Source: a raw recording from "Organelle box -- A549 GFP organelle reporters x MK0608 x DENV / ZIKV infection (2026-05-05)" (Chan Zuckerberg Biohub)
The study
Live A549 human lung adenocarcinoma cells, carrying one GFP organelle marker and one mCherry virus reporter per well, are imaged with or without dengue or Zika virus, and with MK-0608 (an inhibitor of viral genome replication) or its solvent DMSO.

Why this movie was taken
It is one field of many, not chosen for what it shows, from the uninfected, 30 µM MK-0608 arm. Companion movies show uninfected DMSO and Zika-infected DMSO wells. Top left: GFP-G3BP1, a stress granule marker (maximum projection, perhaps not the whole cell depth). Top right: label-free phase, one plane. Bottom left: mCherry pAL17, a Zika translocation sensor; from general knowledge, such sensors are anchored in the endoplasmic reticulum and enter the nucleus once cut by viral protease. Bottom right: merge, GFP green, mCherry magenta. Spinning-disk confocal, 0.353 µm per pixel, fixed contrast, gamma 0.7; bright parts can saturate. Only 4 frames, at 0, 6, 12 and 18 h after the first, so cells may move, divide or detach unseen. Bleaching, drift and focus are uncorrected.

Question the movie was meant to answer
Without virus but with MK-0608, how are G3BP1 and the Zika sensor distributed, and do they, or the cells' number and shape, change over 18 h?

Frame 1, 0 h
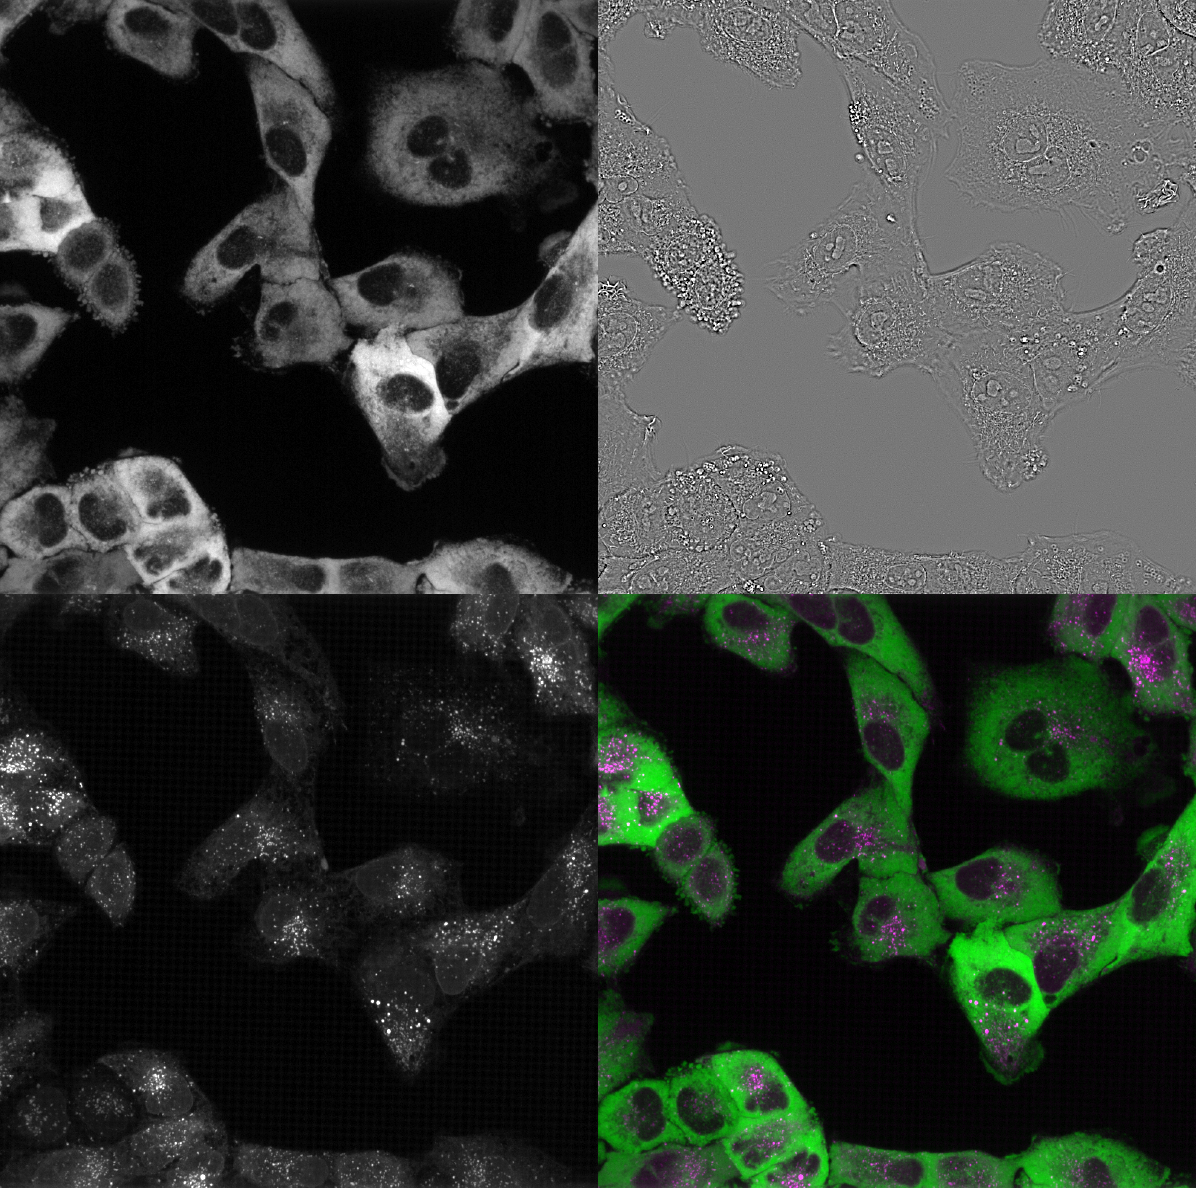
These A549 lung carcinoma cells are in a basal, unstressed state by the G3BP1 criterion. G3BP1 is an RNA-binding protein that normally stays dispersed in the cytosol; when translation initiation stalls and mRNA leaves polysomes, it helps condense that mRNA into stress granules. Here GFP-G3BP1 fills the cytoplasm smoothly, is largely excluded from nuclei, and forms no clear granules. Its level varies several-fold between neighbours, probably reflecting uneven expression and cell thickness.

The Zika sensor should stay tethered to the ER until viral protease frees its mCherry to enter the nucleus. With no virus, nuclei show no accumulation: sensor signal is a faint cytoplasmic haze, with nuclear outlines in some cells, plus bright, mostly juxtanuclear puncta. These lack G3BP1 counterparts, so they are not stress granules; they may be lysosomes holding degradation-resistant mCherry, or sensor aggregates.

The cells grow as subconfluent islands and chains, mostly well spread, including one broad, flat cell with two nuclei. One compact pair is covered in small surface protrusions and looks granular in phase; it could be recent daughters or cells losing adhesion.

MK-0608, a nucleoside analogue, targets viral RNA synthesis, so this arm tests whether the drug alone disturbs G3BP1, the sensor or growth. One frame cannot yet say.

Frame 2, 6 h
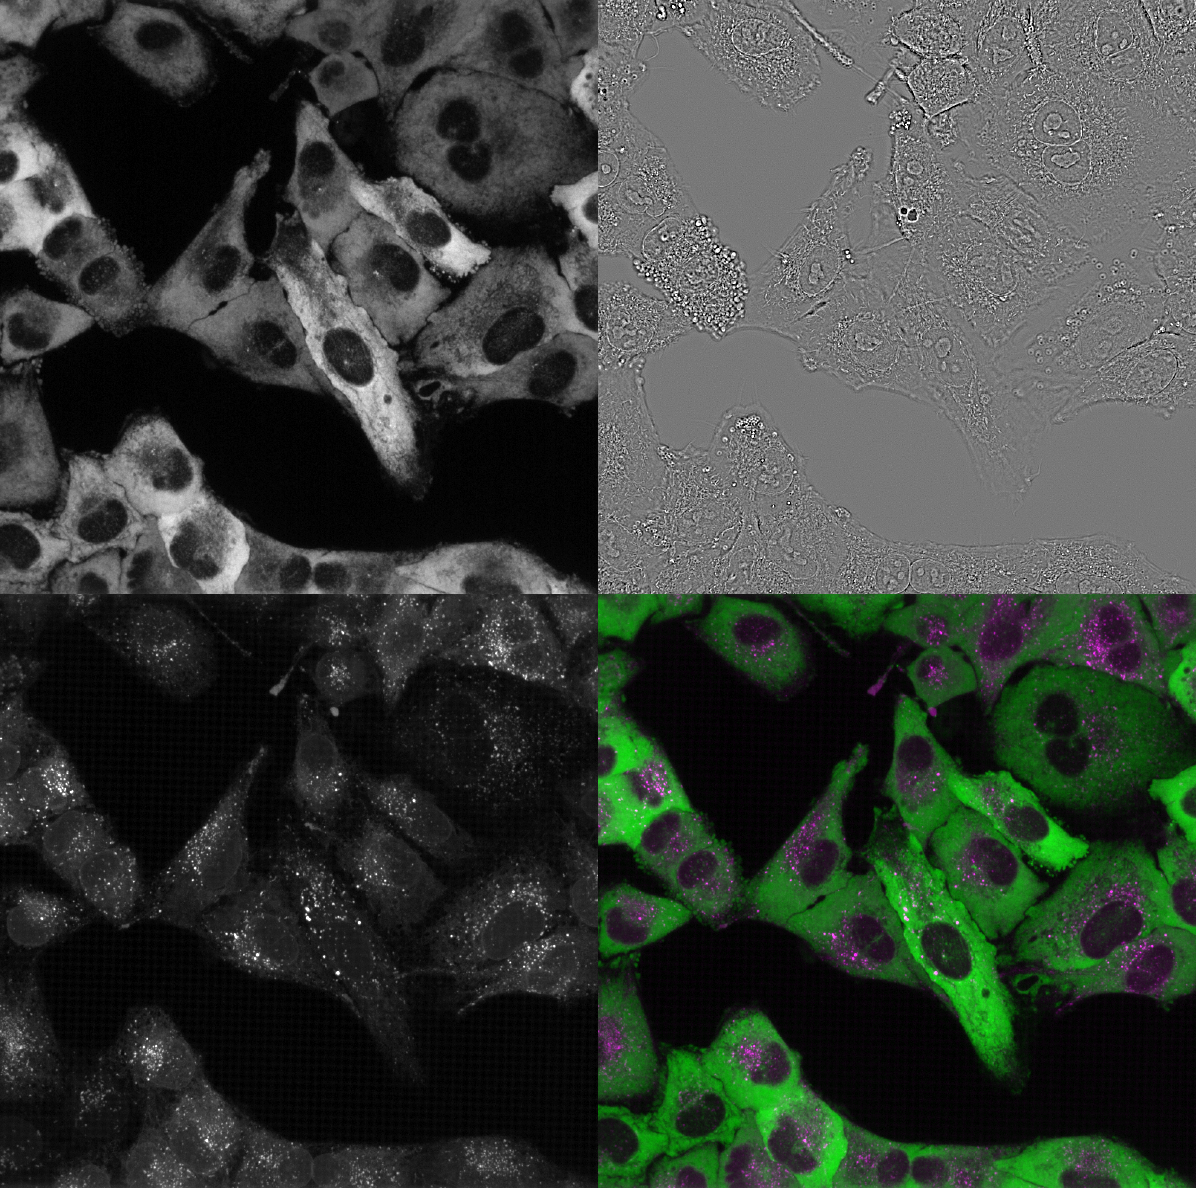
The cells stay motile and adherent under MK-0608, with no stress granule response. The open chain has become a broader group with more cell-cell contacts, and G3BP1-filled cells cover about two thirds of the field, up from about half. One high-G3BP1 cell with large sensor puncta, probably the one at the chain's tip earlier, is now a long spindle. If it is the same cell, it lengthened mainly into the group: its nucleus moved back by roughly 24 µm, while the thin lamella at its free tip gained only about 4 µm of open substrate. A neighbour has drawn out a narrow process that could be a trailing tail or a new protrusion.

Two compact cells with raised edges and similar G3BP1 levels now abut at the top of the group; they could be recent daughters. Without a visible mitosis, division cannot be separated from migration into view.

G3BP1 remains smooth and cytosolic, so polarising and crowding are not condensing it. Sensor puncta persist beside nuclei, more scattered in elongated cells, perhaps as vesicles redistribute with the cytoskeleton. Several nuclei carry a faint sensor haze, without clear enrichment that would suggest cleavage.

The protrusion-covered pair remains attached and is more spread along one edge, weakening the idea that it was detaching. The binucleate cell still has both nuclei.

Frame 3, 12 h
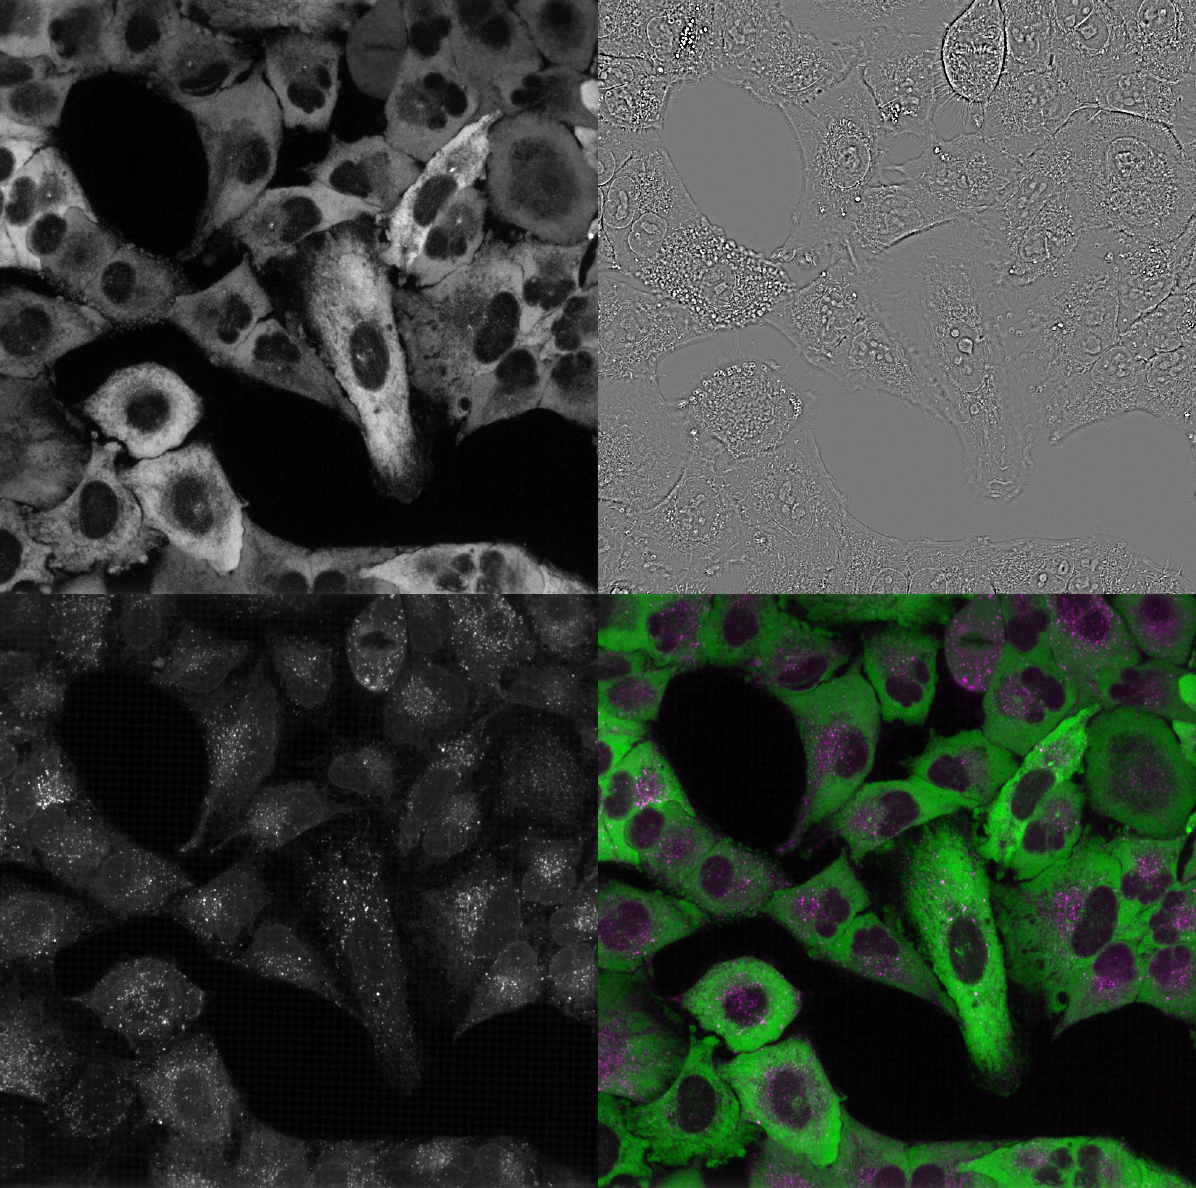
The culture is still cycling under 30 µM MK-0608. One cell has rounded up at the edge of the upper group, with chromosomes aligned on a metaphase plate visible in phase; G3BP1 fills the cell almost up to the plate, while the sensor leaves a broader clear zone around it, as expected if mitotic ER is kept off the chromosomes. Sensor puncta are scattered through the cell. A single frame cannot separate normal progression from arrest.

Many interphase nuclei are lobed, some in neighbouring pairs. Several cells of the lower island already had lobed nuclei at 0 h, and the companion DMSO wells show many, so lobing is neither new nor dependent on the drug and does not by itself mark recent division. Division and migration together probably explain the crowding, which now encloses the upper gap.

The spindle cell has fanned out a broad lamella at the end facing the group. Its narrow tip barely advanced but also carries a thin lamella, so its front is still undecided. The binucleate cell's near edge has drawn back by roughly 30 µm and its two nuclei are no longer separately resolved; it has probably thickened or shifted toward the field edge. The protrusion-covered pair has spread further. A G3BP1-rich cell below has become compact and granular, perhaps retracting or approaching mitosis.

G3BP1 stays diffuse, and interphase nuclei show no clear sensor accumulation.

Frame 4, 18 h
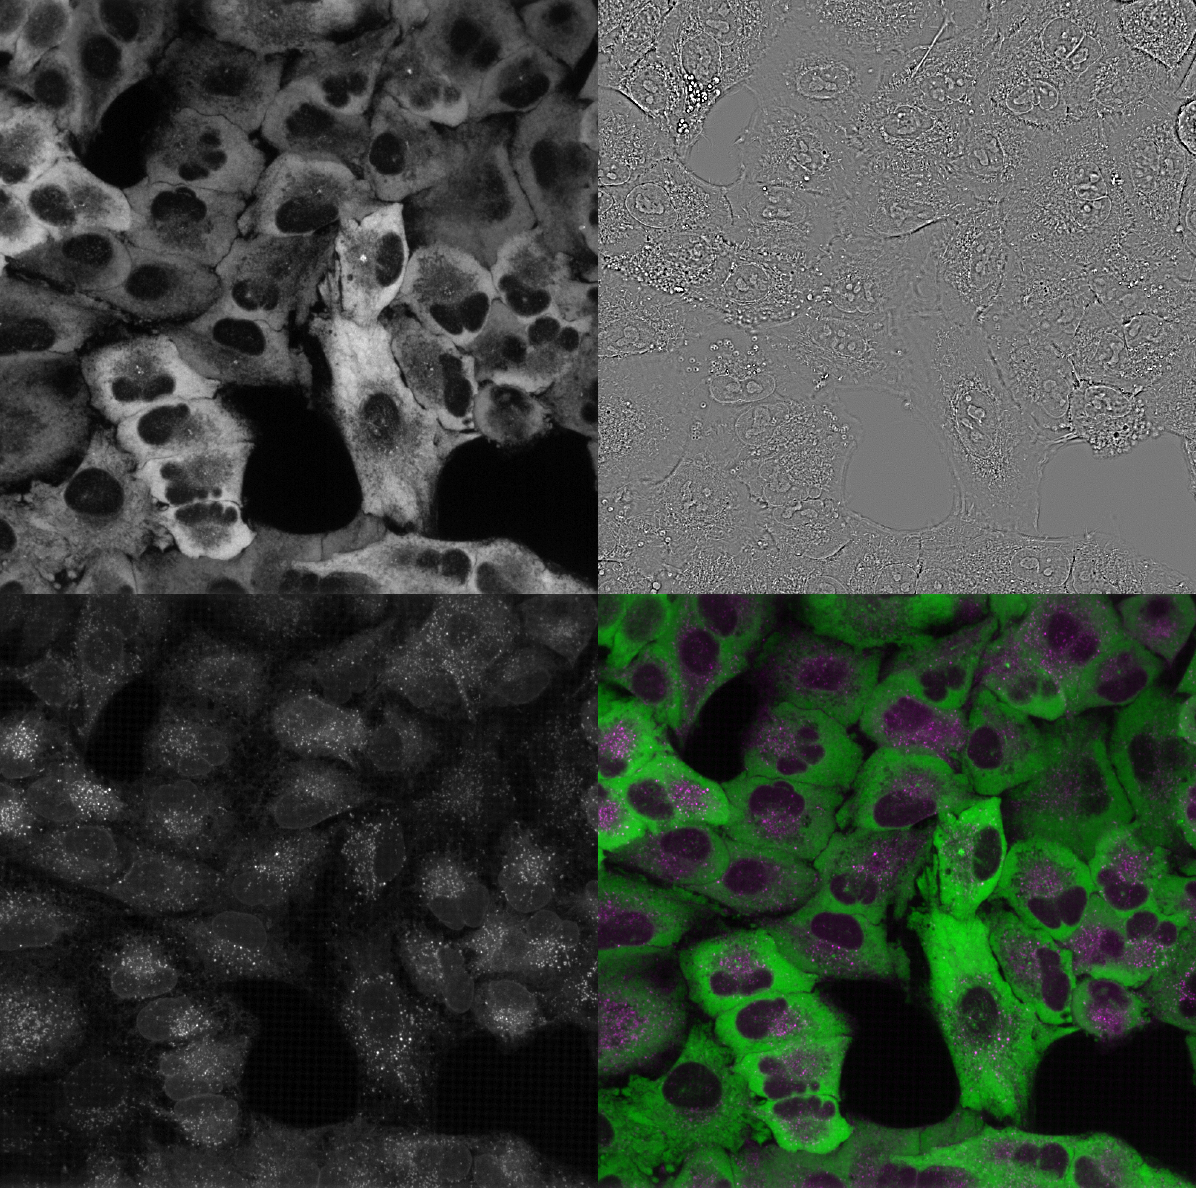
The culture is completing divisions and closing its gaps under MK-0608; G3BP1-filled cells now cover nearly nine tenths of the field. Where two G3BP1-rich cells sat at the lower left, four similarly bright cells now form a column, most with lobed nuclei, so both probably divided. This favours mitosis for the compact cell I flagged earlier. The lowest two nuclei face each other and include small separate-looking bodies: late-fusing lobes or micronuclei. Lobed nuclei with such bodies also occur in the DMSO wells, so the drug is not needed to produce them. No metaphase cell remains at its earlier site, which argues against arrest there, although its daughters cannot be traced. A rounded cell at the field edge may be another entering or leaving mitosis.

The spindle cell now shows its front: its narrow end has broadened to reach the lower sheet, its nucleus has moved about 20 µm that way, and its opposite end has withdrawn. In the protrusion-covered pair, the cell nearer the group's centre has flattened and shed most of its knobs, while its partner is still granular. A different compact, knob-covered cell stands at the group's lower free edge.

G3BP1 remains diffuse; isolated juxtanuclear specks, one very bright, do not make a stress granule response, and similar specks were present earlier and occur in DMSO wells. The sensor stays in cytoplasmic haze, nuclear rims and puncta, without clear nuclear enrichment, as expected without viral protease.

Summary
These A549 cells kept migrating, dividing and spreading for 18 h in MK-0608 without mounting a stress granule response. G3BP1 condenses with mRNA when translation initiation stalls; here it stayed dispersed in the cytosol at all four times. The virus sensor, probably ER-tethered until viral protease cuts it, as in a published flavivirus reporter (PMC9640912), stayed as cytoplasmic haze, nuclear rims and puncta.

At 0 h the cells formed islands and chains with wide gaps. By 6 h they had made more contacts, and one G3BP1-rich cell had become a long spindle. At 12 h one cell was in metaphase. By 18 h two G3BP1-rich cells had apparently become four, no metaphase cell remained at the earlier site, and the spindle cell had bridged to the lower sheet. Division, spreading and probably immigration shrank the gaps. A pair covered in protrusions stayed attached and spread, one cell losing most of its knobs.

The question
Largely answered. Without virus, G3BP1 is diffuse and largely excluded from nuclei at 0, 6, 12 and 18 h; isolated juxtanuclear specks occur throughout and in DMSO wells. Sensor signal in interphase nuclei stays about level with the surrounding cytoplasm (ratio roughly 0.9 to 1.0). Both readouts can respond: in a Zika-infected DMSO field, many nuclei fill with sensor and many cells form bright G3BP1 granules by 12 to 18 h. The cover of G3BP1-filled cells rises from about 53 to 88% and nuclei counted by eye from roughly 33 to 50. Two uninfected DMSO fields also fill in (about 66 to 81% and 60 to 82%) and show mitoses and protrusion-covered cells, so no gross drug effect on growth or shape is evident. A few fields cannot exclude a small one. Sensor puncta dim while mean sensor signal in cells barely falls; DMSO puncta dim too, so this need not be a drug effect. Six-hour gaps could hide transient granules or deaths.

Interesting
1. Lobed nuclei, some with separate-looking small bodies, look more common at 12 and 18 h, but some are present at 0 h and they are abundant in DMSO from the start. The drug is therefore not required; A549 instability, incomplete re-rounding after mitosis or light exposure remain possible. Imaging a DNA marker every few minutes, with reduced light, would separate these.

2. The brightest G3BP1 cells form no granules, although G3BP1 overexpression alone can drive them in other work (PMC13036192). GFP-G3BP1 may be below that threshold. The same reporter does condense in infected wells, so it is competent; quantifying total G3BP1 and adding arsenite would test the threshold. The four bright cells at 18 h also suggest that level is inherited through division, which lineage tracking could check.

3. Sensor puncta sit beside nuclei and lack matching G3BP1. Lysosomal mCherry is plausible, since such red proteins resist lysosomal proteases (PMC10085801), but unproven; LysoTracker or LAMP1 co-imaging would distinguish it from aggregates.

